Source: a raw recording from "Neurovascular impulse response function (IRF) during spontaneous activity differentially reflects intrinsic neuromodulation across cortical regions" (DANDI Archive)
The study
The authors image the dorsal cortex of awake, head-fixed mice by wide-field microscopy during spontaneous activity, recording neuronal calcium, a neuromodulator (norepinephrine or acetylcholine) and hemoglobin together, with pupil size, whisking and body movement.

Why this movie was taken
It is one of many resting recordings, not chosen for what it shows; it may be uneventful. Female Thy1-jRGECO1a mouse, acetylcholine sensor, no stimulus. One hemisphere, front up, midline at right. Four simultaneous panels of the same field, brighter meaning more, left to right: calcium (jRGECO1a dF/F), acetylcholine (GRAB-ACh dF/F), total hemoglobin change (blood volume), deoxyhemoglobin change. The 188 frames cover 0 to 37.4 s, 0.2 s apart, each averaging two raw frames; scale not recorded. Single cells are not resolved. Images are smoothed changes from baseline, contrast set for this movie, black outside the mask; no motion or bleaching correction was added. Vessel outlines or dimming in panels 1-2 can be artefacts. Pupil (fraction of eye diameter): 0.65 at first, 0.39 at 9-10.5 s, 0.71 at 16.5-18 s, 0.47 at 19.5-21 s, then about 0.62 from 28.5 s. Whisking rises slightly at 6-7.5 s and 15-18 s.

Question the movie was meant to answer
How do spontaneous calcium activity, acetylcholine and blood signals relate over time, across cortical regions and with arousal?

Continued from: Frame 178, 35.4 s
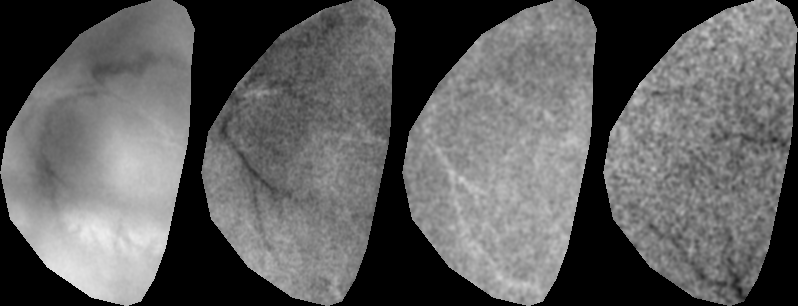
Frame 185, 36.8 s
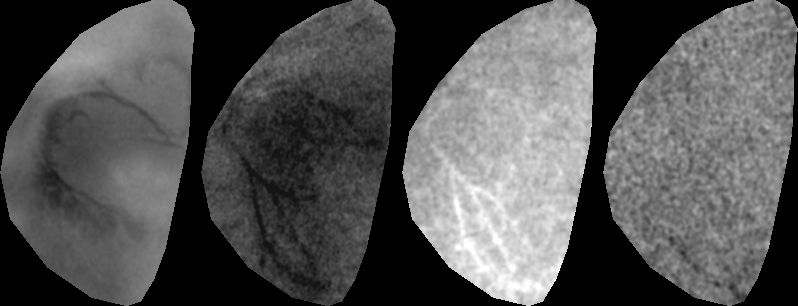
Posterior cortex draws a blood-flow response to its 35.4 s burst, while neuronal activity moves on. Presumed visual cortex loses its focus by 36.0 s as the lateral margin, barrel-like patch and central cortex activate in turn. By 36.4 s this activity has collapsed into the crescent-shaped low; the lateral margin and medial central cortex rebound briefly at 36.6 s, but by 36.8 s the crescent is deeper than before, with only a frontal-lateral strip recovering. Adaptation or inhibition could end such brief activation.

Blood volume is still low at 36.0 s, then climbs, most in posterior cortex and its branching arteries. Its site and 1-1.4 s delay fit neurovascular coupling to the posterior burst, and the frontal rise suggests an added global dilation. Deoxyhemoglobin first refills the veins, then edges down, so washout is just beginning.

Acetylcholine signal is evenly raised at 36.0 s, then plunges. Dark arteries show absorption contributes, but the fall is deepest centrally, not where blood volume is highest, so calcium crosstalk or reduced release probably adds to it. The pupil stays near 0.62, giving no arousal explanation.

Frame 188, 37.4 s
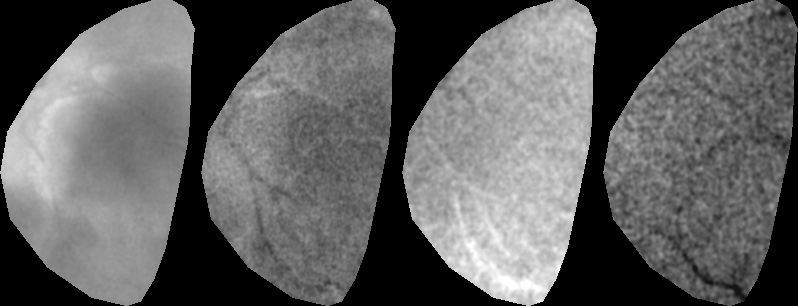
The lateral territory that fell silent at 36.4 s now switches to firing, while oxygenated blood drains from posterior cortex. A small anterolateral frontal focus flares at 37.0 s as medial central activity fades. By 37.2 s the crescent-shaped low has inverted: the lateral, probably somatosensory, arc and a presumed parietal band fire together, while the barrel-like patch inside the arc stays weaker. By 37.4 s the parietal part has faded, and the lateral arc persists around quiet central cortex. Reuse of the same territory fits rebound from shared silence, though a thalamic volley could also start it.

Acetylcholine signal jumps at 37.2 s, most laterally. Blood volume eases only slightly and deoxyhemoglobin falls, so absorption may contribute, but the match in timing and place suggests calcium crosstalk or local release.

Blood volume peaks near 37.0 s, then its arteries fade; the new burst is too recent for a response. Deoxyhemoglobin sinks deepest in the posterior vein about 2 s after the 35.4 s burst, consistent with the washout that was just beginning. The recording ends before the lateral burst's vascular response could appear.

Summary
Cortical neurons fire in regional patterns, arterioles adjust local blood volume, and inflow washes deoxyhemoglobin out of veins; basal forebrain acetylcholine may bias all of this. Calcium mostly alternated between connected territories. Posterior, presumably visual, cortex was silent behind a sharp border at 0.0 s and burst at 9.2 and 10.0 s while the pupil was small. Around 16.2-17.2 s, with the pupil widest and whisking slightly up, calcium became more uniform, acetylcholine signal rose and deoxyhemoglobin fell steeply. A lateral low returned at 18.2 s, and patchy bursts from 19.4 s as the pupil narrowed. Frontal-parietal co-activation appeared at 23.4 s, and central, lateral and presumed parietal cortex fired strongly from 31.4 to 33.2 s, though the pupil stayed near 0.62. Regional blood volume followed regional calcium by about 1 s, within larger field-wide swings; deoxyhemoglobin lows recurred about every 5 s up to 17.2 s, usually 0.4-1 s after blood-volume peaks. By 37.4 s the lateral arc had reactivated around quiet central cortex, while posterior arteries held more blood and a posterior vein less deoxyhemoglobin.

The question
Partly. Calcium and blood volume are related most clearly: with the field-wide signal removed, a region's calcium predicts its own blood volume 1.0-1.2 s later (correlation about 0.5, against at most 0.18 after time shifting), and two other recordings of this mouse agree. Global swings, possibly vasomotion, follow calcium only weakly. Acetylcholine is less certain. Same-frame calcium and hemoglobin together account for about 90% of its field-wide variation, and it darkens in dilated arteries and deoxygenated veins, so absorption is strong. It was high near the smallest pupil (8.4-9.2 s) and low with a wide pupil at 0.0 s. What calcium and hemoglobin do not explain was largest at 18.0-19.4 s, just after the widest pupil, as arousal-linked release would predict, but one arousal cycle cannot establish a relation.

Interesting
1. Posterior cortex repeatedly falls silent behind a similar border, then bursts (8.8-9.2, 9.6-10.0, 35.2-35.4 s), though some silences, as at 11.2 s, are not followed by a burst at once. This could be a local off-state with rebound in an awake animal. The pattern is clear; the mechanism is uncertain. Laminar recordings, retinotopic mapping and thalamic silencing could test it.

2. Oxygenation and blood volume separate. Deoxyhemoglobin is equally low at 7.6 and 17.2 s, but blood volume had clearly risen only before the first. Faster flow could raise oxygen supply without greater volume, or arousal could shift the optical baseline. I am moderately confident in the separation, less in its cause. Laser speckle flow imaging and tissue oxygen probes would help.

3. Acetylcholine signal matches regional calcium within 0.2 s (9.2, 37.2 s), with no delayed tail, which points to crosstalk. Yet its size, about 0.17% per 1% calcium, exceeds the 3-9% jRGECO1a bleed-through reported for a comparable two-color system (PMC11177117), so finely patterned cholinergic release may add to it. A non-binding sensor mutant, absorption correction and cholinergic axon imaging or silencing could separate them.

